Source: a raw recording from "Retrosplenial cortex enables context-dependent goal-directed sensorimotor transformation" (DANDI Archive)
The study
Thirsty head-fixed mice learn to lick for water within 1 s of a 3 ms single-whisker deflection, but only during one of two background noises, which alternate every 20 trials; licking after a 10 ms tone is always rewarded. The authors ask how context affects cortical activity between sensation and movement.

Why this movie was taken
It is one session excerpt from that collection, not chosen for its content. Awake mouse RD056 (male, P87); left dorsal cortex, widefield fluorescence through the cleared skull; single cells not resolved. GCaMP6f in layer 2/3 excitatory neurons (line inferred; the file says GFP): brighter means more population calcium, but blood volume and movement also alter brightness. One dF/F panel, each pixel's 25th percentile subtracted, black -0.9% to white +3.2%; no haemodynamic, motion or bleaching correction added. Anterior right, lateral up, midline at bottom; top right corner is outside the brain. 200 frames, 0-29.85 s, each averaging 15 raw frames at 100 Hz (0.15 s); pixels 27.8 µm. Brown noise (whisker rewarded): whisker deflections at 2.9 and 21.2 s, no-stimulus trial at 10.4 s; no lick response logged in any. Approximate atlas positions (x,y %): whisker S1 (36,42), whisker S2 (34,26), tongue/jaw M1 (74,52), whisker M1/M2 (70,81), retrosplenial (43,90).

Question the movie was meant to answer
Does dorsal cortical fluorescence change around whisker deflections or at other times, and if so where and when?

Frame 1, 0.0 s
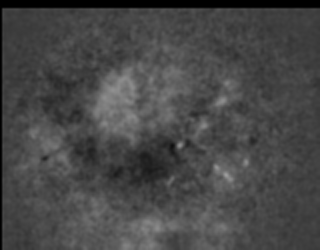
The left dorsal cortex of an awake mouse is filmed as a sheet of layer 2/3 excitatory neurons, whose pooled calcium is reported by GCaMP6f. In mice generally, a whisker deflection travels through brainstem and thalamus to whisker S1, then within tens of milliseconds to S2 and whisker motor cortex; tongue/jaw M1 typically becomes active with licking. Each frame averages 0.15 s, so the order of those first steps will be largely blurred. The experiment asks whether this sheet changes around deflections at 2.9 and 21.2 s, in a noise context where whisker-triggered licking is rewarded, or at other times, without any logged lick.

Nearly 3 s before the first deflection, the cortex is already unevenly active. Whisker S1 stands modestly above its own low baseline as a broad patch reaching toward S2, retrosplenial cortex near the midline is weakly raised, and the cortex between them sits low. Tongue/jaw M1 shows no comparable broad rise. This probably reflects spontaneous activity or self-generated whisking, though whiskers are not filmed and uncorrected blood volume could contribute. The small bright and dark spots anteriorly are more likely vessel edges shifting with slight movement than active neurons.

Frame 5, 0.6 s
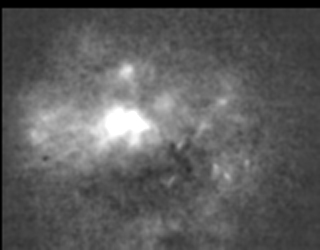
Whisker S1 fires a strong, focal population event more than 2 s before the first logged deflection. Between 0.5 and 0.6 s its calcium signal jumps past the top of the display range near the expected barrel field. A smaller separate focus appears laterally, close to S2, in the same frame. S1 and S2 are reciprocally connected in mice, so co-activation fits, but 0.15 s averaging cannot show which led. The jump is too abrupt for blood volume and too compact for simple brain movement, so synchronous neuronal firing is the likeliest source. The trigger could be an unlogged whisker contact, self-generated whisking or a spontaneous burst.

Before this, whisker S1 as a whole held its raised level of about 1%, with its medial side brightening slightly, while activity grew posteriorly, probably in visual or association cortex, and extended toward S1 by 0.5 s. Whether that rise helped recruit S1 is unclear. Whisker and tongue/jaw motor cortex show no comparable surge, so the strong response remains mainly sensory.

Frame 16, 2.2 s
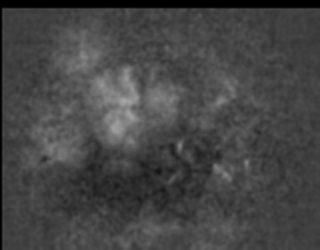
The S1 population burst spreads, then falls by about half, all before the first logged deflection. By 0.9 s the saturated core has enlarged posteriorly, and a bridge of activity joins it to the lateral focus near S2, probably through local and S1-S2 excitatory connections. A weak rise also appears along the midline from retrosplenial cortex toward whisker M1/M2. By 1.2 s whisker S1 has dropped from around or above 3% to between 1.5 and 2%, a fall over about 0.3 s that fits GCaMP6f decay once the strongest firing ends.

S1 does not go quiet: it stays above its pre-burst level of about 1% until 2.1 s and rises slightly again at 1.8-2.0 s, so neurons there probably keep firing. Modest activity also shifts anterior to it. A posterolateral patch, perhaps near auditory cortex, peaks around 2.0 s and then weakens, suggesting ongoing spontaneous or whisking-related activity.

The cortex medial to S1 darkens by 2.0 s and this extends posteriorly by 2.2 s. Reduced firing is possible, but delayed blood-volume increase, which absorbs light, could contribute. S1 therefore approaches the deflection with an active, uneven baseline.

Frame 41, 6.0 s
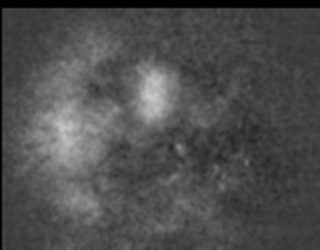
Whisker S1 and S2 brighten together just after the 2.9 s deflection. The medial side of whisker S1 had sunk to baseline by 2.9 s. In the next frame, at 3.0 s, it and a separate focus near S2 rise (peaks about +1.1 and +0.6%), and by 3.2 s the rise has spread through whisker S1, S2, probable auditory cortex and medial S1. The place, pairing and timing fit a whisker-evoked response, but it is one trial on a moving baseline and is much weaker than the 0.6 s burst. Motor cortex rises only slightly. The response fades by 3.5 s, then medial whisker S1 fires again at 3.6-3.9 s and most strongly at 4.5-4.7 s. These bursts are too late for the first sensory volley; recurrent activity or self-generated whisking could drive them.

Between them, around 4.2 s, anterior somatosensory and posterior cortex fall low while a posterolateral patch, probably auditory cortex, strengthens into two foci. At 5.4 s posterior, probably visual, cortex rises with anterior S1 and a broad area near tongue/jaw M1. By 6.0 s the motor rise has faded, while anterior S1, perhaps its limb or face territory, has strengthened.

Spontaneous state changes or unlogged movement could drive these later episodes. The low phase at 4.2 s lifts within about 0.3 s over S1, favouring reduced firing over slow blood-volume change alone.

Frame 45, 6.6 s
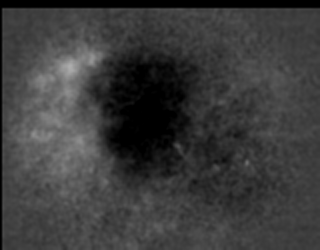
Anterior S1 fires a brief burst and then falls into a deep trough. The focus present at 6.0 s brightens and spreads forward by 6.2 s, probably across mouth or forelimb territory, with a weaker rise near tongue/jaw M1. By 6.3 s only its anterior part remains raised. Unlogged mouth or limb movement could explain this sensory-motor pairing, though no movement is filmed.

Cortex behind and medial to the burst is already low at 6.2 s. Between 6.5 and 6.6 s, a broad area including much of whisker S1 drops below the display floor. A 0.15 s fall fits a synchronous pause in tonic firing, with residual calcium clearing, better than slow blood-volume change alone. Recurrent inhibition or reduced thalamic drive are possible causes, which calcium imaging cannot separate.

Posterior, probably visual, cortex and the posterolateral, perhaps auditory, patch stay raised, so the pause is regional. No logged stimulus falls here.

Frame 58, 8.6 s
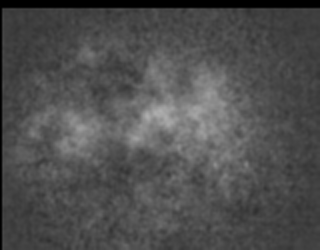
Somatosensory cortex alternates between widespread silence and brief local bursts, with no logged stimulus. At 6.9 s, a compact focus fires in anterior S1, perhaps mouth or forelimb territory, inside what had just been the trough, and it is gone by 7.2 s. The low phase then returns and deepens over whisker S1 and anterior S1 by 7.5 s. By 8.0 s it has partly lifted, and at 8.2 s a small group of neurons fires at the anterior edge of the whisker S1 site.

Recurring within a second, these troughs probably reflect shared pauses in layer 2/3 firing and calcium clearance. Slow, synchronous fluctuations of this kind are known in S1 of quietly awake mice. Blood volume alone would be too slow.

By 8.6 s the whisker focus has faded, while activity spans anterior S1 toward tongue/jaw M1, with a separate posterior, probably visual, patch. The auditory-side patch had largely faded by 7.5 s. Recovery is therefore staggered by region; unlogged movement could contribute to the sensory-motor rise.

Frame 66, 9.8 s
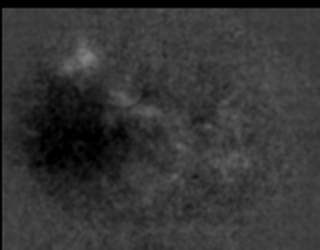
Low activity now moves to posterior, probably visual, cortex, which had stayed raised during the earlier somatosensory trough. Anterior S1 and frontal cortex toward tongue/jaw M1 brighten together by 8.7 s. By 9.0 s the strongest activity lies toward the motor side, and most of it has decayed by 9.3 s. Unlogged mouth or limb movement could explain this, but no lick is logged.

Cortex medial to whisker S1 dims at 9.3 s and partly recovers by 9.6 s, as posterior cortex begins to fall. By 9.8 s much of posterior cortex, up to the back edge of whisker S1, is below the display floor. A fall within about 0.5 s fits a shared firing pause with calcium clearing, though delayed blood volume after the 8.6 s activity could deepen it.

The probably auditory patch returns by 9.0 s and persists beside this trough, so the pause is regional. Brown noise is continuous, so it alone does not explain the patch's timing. No logged stimulus occurs here.

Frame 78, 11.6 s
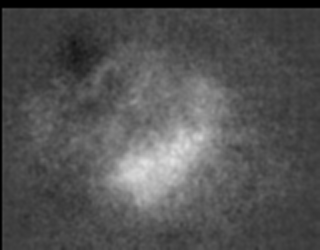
Cortex just medial and anterior to whisker S1 fires a strong, extended burst about 1.2 s after the start of the no-stimulus trial at 10.4 s. By 11.6 s it forms a band from probable trunk and hindlimb S1 forward toward forelimb S1 and the motor border, having been only weakly active at 11.3 s. This fast rise fits synchronous neuronal firing, perhaps with a body or limb movement, though none is filmed. Whisker S1 and frontal motor cortex are not comparably recruited.

The posterior trough lifts unevenly from 10.1 s and is largely gone by 11.3 s. Meanwhile, activity moves from an arc across lateral and anterior S1 at 10.1 s to a brief focus in anterior S1 at 10.5 s, then at 10.8 s to whisker S1 and the cortex just anterior to it, with a smaller rise in S2; this fades by 11.3 s. The whisker S1-S2 rise without a deflection is a useful control: modest co-activation near a stimulus cannot by itself be called evoked, although here anterior S1 takes the larger share.

The probably auditory patch, raised at 10.7 s, is below baseline by 11.3 s and stays low, so regions still pause separately.

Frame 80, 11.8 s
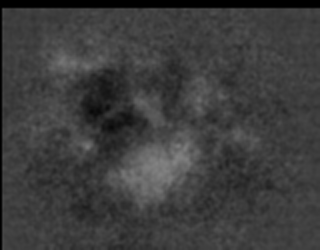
The medial S1 burst is ending: neurons in probable trunk and hindlimb S1 have largely stopped firing together, and their calcium is clearing. The band dims in place by roughly half within 0.3 s, as expected for GCaMP6f decay. Its forward extension toward forelimb S1 fades most, so activity does not travel on into motor cortex; tongue/jaw M1 shows only a faint, small rise.

Meanwhile a firing pause appears to shift from the probable auditory patch into whisker cortex. The patch, still dark at 11.6-11.7 s, is already past its lowest point; the low area reaches toward S2 and S1 by 11.7 s, and by 11.8 s it covers the posterior part of whisker S1 and nearby S2 while the patch itself turns weakly positive. Such quick replacement argues against blood volume as the main cause. The pause could be a travelling drop in excitation or separately timed regional pauses; inhibition linked to the neighbouring burst is also possible, but untested here.

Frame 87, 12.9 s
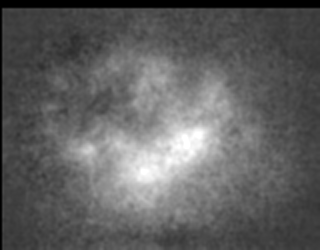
Limb and trunk somatosensory cortex fires a second, stronger burst, about 1.3 s after the last, now within a broad activation of dorsal cortex. The earlier burst decays almost to baseline by 12.3 s, while the probably auditory patch and posterior, probably visual, foci rise. By 12.6 s only one visual-side focus remains strong and its neighbours have dropped low, so posterior regions still switch separately.

Activity then builds across anterior S1 toward the motor border at 12.6 s and widens by 12.8 s. At 12.9 s a band with two saturated cores, probably trunk/hindlimb and forelimb S1, reaches the motor border. This abrupt rise fits synchronous firing, perhaps with a body movement or arousal shift; neither is recorded here. The general haze could include scattered light or movement.

Whisker S1 lifts out of its pause but stays comparatively weak, and tongue/jaw M1 rises only modestly. No logged stimulus falls here, so this burst is not whisker-evoked by the task.

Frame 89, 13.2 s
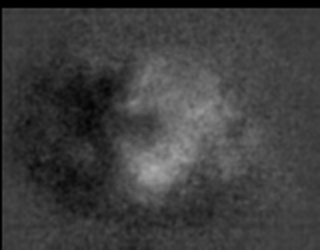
The broad activation breaks up region by region, and posterior cortex drops into a firing pause. Neurons in probable forelimb S1 and the visual-side focus lose much of their shared activity by 13.1 s, while the probable trunk/hindlimb group holds a compact, saturated core for one more frame and then dims by 13.2 s. The limb band therefore contains at least two populations with separate timing, perhaps following different body parts in an unfilmed movement.

The pause is first clear behind whisker S1 at 13.1 s, then by 13.2 s covers probable auditory and visual cortex up to whisker S1's posterior edge. That speed fits reduced firing with calcium clearance better than blood volume alone, although movement could add to the loss of the general haze. Anterior S1 toward the motor border stays moderately active, and a small focus appears at whisker S1's anterior edge, so silence stops partway across somatosensory cortex. No logged stimulus falls here.

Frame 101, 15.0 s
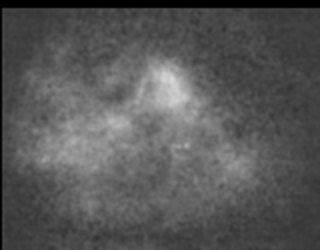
Dorsal cortex falls into a wide firing pause, then re-engages over about a second. By 13.5 s the silence has spread from posterior cortex through the limb band and most of S1. Whisker S1 is the exception: neurons at its anterolateral edge stay weakly active, and by 13.8 s a compact group at the expected barrel site fires while the cortex around it remains low. So a local whisker-region event can occur within a pause, again without a deflection.

Medial cortex, from trunk/hindlimb S1 toward retrosplenial, recovers first at 14.1 s, followed by anterolateral S1 at 14.4 s. By 14.7 s posterior, probably visual, cortex and a frontal patch between tongue/jaw and whisker motor areas have joined. At 15.0 s activity concentrates in anterolateral S1, perhaps mouth or face territory, while the visual peak softens and spreads. This sensory, visual and motor co-activation could accompany unfilmed facial movement or raised arousal; no lick is logged. The thin curved streak beside anterolateral S1 may follow a vessel edge.

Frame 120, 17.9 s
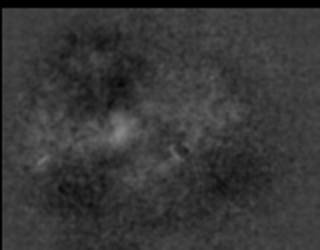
Whisker S1 enters its longest active episode so far, with no logged stimulus. By 15.5 s activity has left anterolateral S1, which drops low, and concentrates at the medial side of the expected barrel site. That group remains strong in every frame through 17.4 s, its core shifting slightly, so neurons there probably kept firing or burst repeatedly; GCaMP6f decay from one burst would be shorter. Sustained self-generated whisking could drive this, although whisker M1/M2 is not comparably raised.

Meanwhile a firing pause appears to move forward: from anterolateral S1 at 15.9 s to the tongue/jaw motor border at 16.5 s, then toward whisker motor cortex by 17.4 s, as activity returns behind it. This could be a travelling loss of excitation or separately timed pauses.

A probably auditory patch, raised at 16.5 s, weakens slowly. By 17.9 s it, nearby S2 and lateral whisker S1 are low, as is posteromedial cortex, leaving a faint remnant of the whisker focus. Pausing neurons fit this drop, perhaps deepened by delayed blood volume after the sustained activity.

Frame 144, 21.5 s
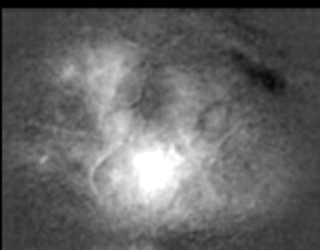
The second deflection, at 21.2 s, is followed by a rise that starts in whisker cortex. In the next frame, at 21.3 s, the medial side of whisker S1 and a separate focus near S2 brighten together (about +1.8 and +1.2%), with only a weaker rise medially toward whisker M1/M2. These are the sites that rose first after the 2.9 s deflection, so whisker-evoked firing is likely. S2 lags S1 by only a few milliseconds in other mice [PMC6972923], so these frames cannot order them.

By 21.5 s a second stage follows, the largest activation so far. Its saturated core is probable trunk/hindlimb S1, the territory of the 11.6 and 12.9 s bursts, and whisker and tongue/jaw motor cortex rise with it. The deflection may have triggered a startle or body movement that recruited this area, or a spontaneous burst may have coincided. Vessel edges sharpen at 21.5 s, so brain motion probably adds to the haze. Anterior S1 near tongue/jaw cortex was already low from 20.7 s, so its silence at 21.3 s was not caused by the deflection.

Beforehand, regions kept taking turns. A deep pause at 18.5 s gave way to anterior S1 activity at 19.1 s, then medial whisker S1 and visual-side activity by 19.6 s. Cortex near the tongue/jaw motor border was active at 20.3 s but silent by 20.9 s, so the deflection met a largely quiet cortex.

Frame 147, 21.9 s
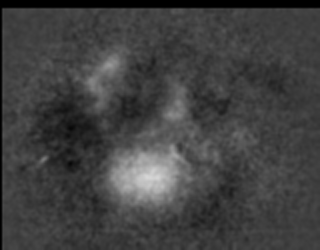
The trunk/hindlimb S1 burst peaks and then decays. Its saturated core widens, mostly posteriorly, by 21.6 s, about 0.4 s after the deflection. By 21.8 s it is dimming in place, and by 21.9 s it remains the strongest activity but well below its peak. Vessel edges largely soften while the core grows, so brain movement cannot explain most of this burst; synchronous firing fits better, followed by GCaMP6f decay.

Neurons near S2, which had begun rising together with whisker S1, form a compact focus that peaks only at 21.6 s, as the medial edge of whisker S1 is already fading. That peak is late for the first sensory volley, so recurrent S1-S2 or movement-related firing probably sustains it. An anterior S1 strip, perhaps forelimb or face, fades more slowly than the general haze.

Cortex posterior to whisker S1 falls into a pause by 21.8 s, which deepens at 21.9 s. Whisker M1/M2 is already falling at 21.6 s, when tongue/jaw M1 reaches its highest level so far, about 1.5%, before losing most of it by 21.9 s. This brief motor rise could accompany a small mouth or body movement, but it leads to no logged lick.

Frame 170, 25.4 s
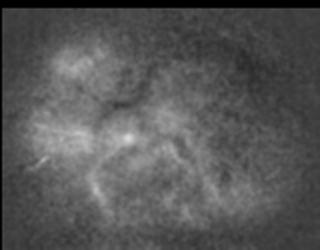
Limb and trunk S1 swings from its large burst into a long trough. The burst site is still near 2% at 22.2-22.4 s, but from 22.5 s dark branching lines break it into several small bright patches, while lateral and anterior S1 are already low. By 23.1 s a dark area with branching edges reaches from S1 toward motor cortex. It then shrinks onto the former burst site, persists at 24.1 s and has largely lifted by 24.8 s. Neurons may pause together, but the place, the 1-3 s delay and the vessel-like branches make increased blood volume a stronger candidate than in earlier troughs; in mouse cortex blood volume follows neuronal activity with a lag taken as about 1.5 s [PMC10592480]. The patches may therefore be active tissue seen between vessels.

Outside it, anterolateral S1 and, weakly, tongue/jaw M1 rise by 23.7 s. Broader frontal activity follows and becomes almost cortex-wide by 24.9 s, strongest in whisker motor cortex, so motor cortex also rises more than 2 s after the deflection. Unfilmed movement or arousal could drive this; no lick is logged.

A focus at the whisker S1/S2 border at 24.8 s is gone by 25.4 s, when probable visual and auditory cortex are raised and frontal cortex fades. Small foci also appear in trunk/hindlimb S1 at 25.2 s and just medial to whisker S1 at 25.4 s. The second lies beside a vessel streak, but its rise within one frame fits local firing.

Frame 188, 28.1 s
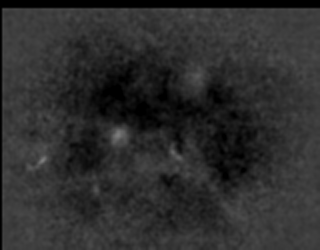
Neurons at the medial border of whisker S1 fire three strong bursts, about 1 s apart and more than 4 s after the last deflection, so all are internally driven or linked to unfilmed movement. The first is compact: the small focus of 25.4 s saturates at 25.5 s and has largely faded by 25.8 s. At 26.3 s a focus at the anterior edge of the probably visual patch joins a weaker cluster at this border, and by 26.7 s the border cluster saturates again. It falls to two small foci by 27.2 s, then saturates a third time by 27.6 s, slightly more medially, so this is renewed firing rather than slow calcium decay.

Anterior S1 partly alternates with it: raised at 26.3 s, low at 26.7 s, raised at 27.2-27.3 s and low at 27.6 s. The two are strongly active together at 27.3 s, however, so simple competition through inhibition is unlikely to explain it all; separate inputs could. The third burst also accompanies a moderate rise along medial cortex toward whisker motor cortex, while visual-side cortex has fallen.

By 28.1 s a broad pause covers S1 and reaches motor cortex, sparing a weak remnant at the burst site and a fainter anterior S1 focus. The fall within about 0.3 s suggests shared silence, perhaps deepened by blood volume.

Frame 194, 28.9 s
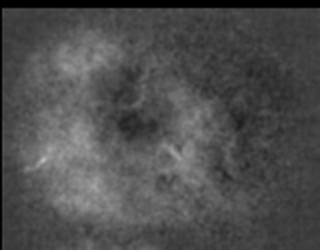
Whisker S1 and the S1 around it sink into a deep pause, then re-engage as activity builds around them. The last burst-site neurons and the anterior S1 focus fade by 28.4 s, and the silence consolidates over whisker S1, neighbouring S2 and more anteromedial S1. A separate low area around tongue/jaw M1 lifts earlier, mostly by 28.7 s, so motor cortex and S1 leave their pauses separately.

Posterior, probably visual, cortex is already rising at 28.2 s, while S1 is still deepening. By 28.8 s probable auditory and posteromedial cortex have joined, followed by medial S1, perhaps limb territory, at 28.9 s. The S1 trough shrinks inward and is nearly gone within 0.3 s, which weakens the case for blood volume as its main cause. Renewed firing fits better, either spreading from active neighbours or through shared thalamic or arousal input. Sharper vessel edges mean brain movement could add to the brightening. No logged stimulus falls here.

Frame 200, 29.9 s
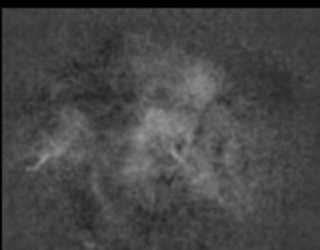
Anterolateral S1, perhaps mouth or face territory, ends the recovery with an abrupt burst, and activity then moves medially as posterior and whisker cortex fall silent again. The burst appears at 29.1 s beside the shrinking trough, then fades as the peak shifts anteromedially by 29.4 s, when a small focus appears medial to whisker S1. Probable trunk/hindlimb S1 fires briefly at 29.7 s, and by 29.9 s activity sits mainly in probable forelimb and anterolateral S1. This could be spreading excitation or successive body-part inputs from unfilmed movement.

Whisker S1, S2 and auditory cortex drop back by 29.7 s, as does posteromedial cortex, so their re-engagement lasted under a second; paused firing fits better than blood volume alone. Tongue/jaw M1 rises little.

Across the recording, strong regional activity often arises without a logged stimulus. Each deflection is nevertheless followed, in the next frame, by a paired rise in whisker S1 and S2 at nearly the same sites. That makes an evoked response likely, but neither is isolated: the first is modest on a moving baseline, the second is overtaken by limb/trunk activity, and a similar S1-S2 pair fired at 0.6 s with no deflection logged.

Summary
Layer 2/3 excitatory neurons of the left dorsal cortex, reported by GCaMP6f as regional population signals, fire in local bursts separated by pauses, and regions largely take turns. Whisker S1 bursts at 0.6-0.9 s, before any logged deflection, and stays active on its medial side from about 15.5 to 17.4 s. Just after each deflection, at 3.0-3.2 and 21.3 s, whisker S1 and S2 rise together. Somatosensory cortex falls silent at 6.6 s and repeatedly afterwards; by 8.6 s activity has returned in anterior S1, the motor border and visual-side cortex. Probable trunk/hindlimb S1 bursts at 11.6 s, again with forelimb S1 at 12.9 s, and most strongly just after the second whisker response, peaking at 21.5-21.6 s. A long trough follows at that site, then bursts at the medial whisker S1 border at 25.5, 26.7 and 27.6 s. By 29.9 s modest activity remains in forelimb and anterolateral S1. Local excitation, shared thalamic or arousal input and unfilmed movement could all contribute; blood volume probably deepens some troughs.

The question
The movie answers it in part: yes, fluorescence changes after deflections, and as strongly at other times. In the first frame after each deflection, medial whisker S1 and S2 brighten together at nearly the same sites, by about 1.1 and 0.6% at 3.0 s and 1.8 and 1.2% at 21.3 s. Another session from this mouse shows a similar pattern after its three deflections, so whisker-evoked firing is likely. After the second deflection, activity then surges in trunk/hindlimb S1 by 21.5 s, with a brief motor rise but no lick. Without deflections, a similar S1-S2 pair fires at 0.6 s, S1 and S2 rise modestly at 10.8 s in the no-stimulus trial, and strong activity occurs in whisker S1 at 4.5 and 15.5-17.4 s, limb S1 at 11.6 and 12.9 s, and the medial whisker S1 border from 25.5 to 27.6 s. Two trials, without movement records or haemodynamic correction, cannot prove that either rise was evoked.

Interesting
1. Probable trunk/hindlimb S1 hosts three large bursts (11.6, 12.9, 21.5 s); the last follows whisker S1/S2 by one frame. It may mark posture shifts or a whisker-triggered startle. I am fairly sure of the repeated site and order, less of identity or cause. Body video, limb EMG and somatotopic mapping would test this.

2. Pauses are regional and often begin or lift within 0.5 s, as at 6.6 and 28.9 s. This suggests local network silence rather than blood volume alone; confidence is moderate, because calcium-insensitive recordings can also dip by about 1% within a frame, though less locally over S1. The 22.5-24.1 s trough, with vessel-like edges, may be largely haemodynamic. Isosbestic imaging with local electrophysiology would separate these, and interneuron recordings could test inhibition.

3. After the second deflection S2 begins rising with whisker S1 but peaks later, at 21.6 s, and outlasts medial whisker S1, still visible at 21.9 s. It could reflect sustained S1-S2 recurrence or later movement-related input; confidence is low from one trial. Averaging many trials at 100 Hz, with whisker video, and silencing S1 after deflection would test it.

